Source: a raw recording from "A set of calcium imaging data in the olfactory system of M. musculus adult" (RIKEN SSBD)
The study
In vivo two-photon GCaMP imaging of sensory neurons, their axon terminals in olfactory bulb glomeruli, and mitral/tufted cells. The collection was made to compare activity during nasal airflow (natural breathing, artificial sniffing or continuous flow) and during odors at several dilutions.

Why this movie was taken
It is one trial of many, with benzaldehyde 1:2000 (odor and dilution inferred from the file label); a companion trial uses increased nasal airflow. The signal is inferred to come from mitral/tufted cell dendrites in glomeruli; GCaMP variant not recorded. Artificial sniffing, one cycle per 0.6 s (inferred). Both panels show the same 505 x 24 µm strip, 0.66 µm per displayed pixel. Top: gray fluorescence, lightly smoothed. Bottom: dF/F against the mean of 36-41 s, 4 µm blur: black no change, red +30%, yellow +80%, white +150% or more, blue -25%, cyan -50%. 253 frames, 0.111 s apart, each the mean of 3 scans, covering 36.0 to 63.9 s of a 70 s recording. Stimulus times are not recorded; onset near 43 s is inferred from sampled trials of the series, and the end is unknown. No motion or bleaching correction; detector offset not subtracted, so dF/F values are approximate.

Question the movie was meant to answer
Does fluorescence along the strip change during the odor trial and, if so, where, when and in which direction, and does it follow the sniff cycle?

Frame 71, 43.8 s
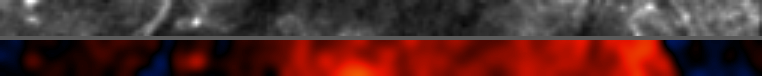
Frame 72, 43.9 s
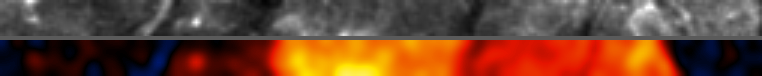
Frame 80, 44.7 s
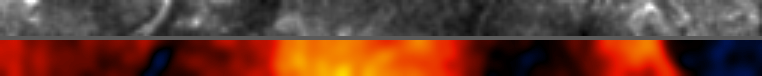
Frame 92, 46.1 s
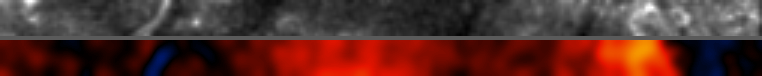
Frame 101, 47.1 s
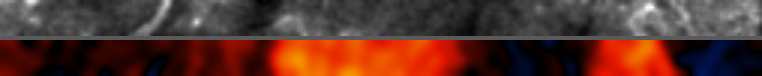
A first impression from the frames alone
The two odor-responsive compartments swap rank within a few sniffs, then drift in opposite directions. Seen: at 43.9-44.0 s the stretch is the stronger responder (about 80% on average, locally above 110%). From about 45.5 s the ring side is stronger. Ring-side peaks hold near 65% and grow to about 75% by 55 s, while stretch peaks halve within about two sniffs and settle at 30-48%. Known: receptor adaptation and presynaptic inhibition can reduce glomerular output during a sustained odor. Inference: the glomerular pattern for one odor is rewritten within about 1.5 s of constant stimulation, so a first-sniff readout and a steady-state readout would rank these glomeruli oppositely. The slow growth on the ring side is harder to explain than the decline. It would fit facilitation, fading local inhibition or disinhibition as the neighbor weakens. Shared bleaching or fading odor alone cannot give opposite trends, but local focus drift could.

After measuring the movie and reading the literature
Two odor-driven glomerular regions follow different time courses
In one recording of one odor lasting about 12 seconds, one patch of the mouse olfactory bulb answered the first two sniffs strongly and then dropped to half, while a nearby patch dipped slightly and climbed back, so their relative strength changed within three sniffs.

No repeat odor trial, other dilution, concentration trace or input imaging was available, so everything here rests on one trial and two regions, and the cause is untested.

Both regions respond to benzaldehyde in step with the sniff cycle, on different time courses. The long dim stretch gives 78 and 79% dF/F on the first two sniffs, 47% on the third, and 29-34% by 53-55 s. The ring core gives 59, 86 and 73%, dips to 64% near 47-49 s and returns to about 80%. By dF/F peak the ring core leads in 19 of 20 sniffs and the whole ring side in 18 of 20, so the order changes between sniffs 1 and 3.

The literal swap is fragile. In raw fluorescence change the ring leads in 20 of 20 sniffs, and a detector offset within the range allowed by the display would cut its dF/F lead to 12 or even 5 of 20. The changing ratio does not depend on scaling.

The opposite drifts are unequal in strength. From 46 to 55.4 s the stretch falls at 0.90%/s in 21 of 21 sub-columns and the ring side rises in 8 of 8, the core at 1.81%/s. But silent tissue on the left also falls (32 of 32 columns) and tissue on the right mostly rises (8 of 9). Against the airflow trial the ring rise remains clear (+1.58%/s), while the stretch's late decline is marginal (-0.58) and loses significance in a slightly shorter window. The ring rise is recovery from a dip and largely tonic.

Frame averaging (3 scans) and 4 um blur could soften peaks but not create a halving by sniff 3; fitting the sniff cycle leaves the slopes unchanged. The excerpt ends with the stretch still elevated, and landmark correlation falls at odor onset, so a small axial shift is not excluded.

The best description is glomerulus-specific adaptation and recovery in bulb output (inferred). A concentration overshoot acting on glomeruli of different sensitivity would do as well; non-monotonic glomeruli are common. Disinhibition by the weakening stretch fits the timing poorly.

The kind of finding is in print: adapting and facilitating responses in different glomeruli to one odorant, with relative patterns changing over successive inhalations (PMC8059884). What is left is one 12 s example. The source paper was not found, so whether it plots this trial is unknown.

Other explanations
1. Odor concentration overshoots and then falls. A less sensitive stretch would track it; a more sensitive ring region inhibited at high dose would dip and recover. About 35%, compatible with the description above but stimulus-driven. For: non-monotonic mitral/tufted glomeruli are common in a set that included benzaldehyde. Untested: no concentration trace or other dilution.
2. Literal swap is a normalization effect. About 40%. For: ring leads 20 of 20 sniffs in raw change, and plausible offsets remove most of its dF/F lead. Against: at 0.218 it still leads 5 of 20. The true offset is unknown.
3. Slow background drift or small focus shift. About 30% as the source of much of the stretch's late decline, about 7% for the main effect. For: neutral columns drift, correlations fall, stretch stays elevated. Against: the drop by sniff 3 and the ring slope are several times larger than neutral drift; sniff modulation persists; lateral shift of landmarks during odor is up to 0.5 px (about 0.3 um). Axial shift was not measured.
4. Airflow or pressure change adds to the first sniffs. About 15% as a material part. For: the sniff-responsive middle region rises at onset in both trials (30 vs 23%). Against: airflow moves the stretch only about 16 to 4%, versus 79 to 35%.
5. Uniform bleaching. Under 5%: opposite signs.

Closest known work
PMC8059884 (opened in passages) is nearest. Glutamate onto mitral/tufted dendrites shows adapting, facilitating and biphasic responses over successive inhalations, differing between glomeruli for the same odorant; relative patterns depart from the first 387 ms bin by the second, and dendritic calcium follows glutamate (r 0.87-0.90 for the adaptation index). Differs: 2-4 s odors, mainly a glutamate sensor, no named pair changing order. Left as new: only a single 12 s example with a dip and recovery in one region.
PMC11908152 (opened in passages): non-monotonic concentration responses of mitral/tufted glomeruli; supports rival 1. Differs: compares concentrations.
PMC8474650 (opened in passages): output adapts more than input, with heterogeneous glomeruli. Differs: between odor pulses.
PMC4585128 (abstract only): prolonged odor reduces later glomerular responses, attributed to peripheral input. Differs: before/after test.
PMC4672005 (abstract only): adaptation and concentration alter mitral/tufted profiles in similar ways. Differs: different kind of measurement and question.

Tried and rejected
Display saturation: clipping is in the gray panel only (about 2% of pixels in one ring block); gray-based ring values may be slightly low, dF/F is not affected. Lateral motion: landmark tracking with a positive control (2 px imposed, 2.00 read); a first attempt failed with an error. Aliasing of the 0.6 s cycle by 0.111 s frames: slopes kept their sign and size with the cycle fitted. Sniff drive: middle-region amplitude stable at 9.5-10.2. An earlier statement that neutral regions barely drift, and that an offset near 0.22 removes the swap entirely, did not hold in a check and is withdrawn.

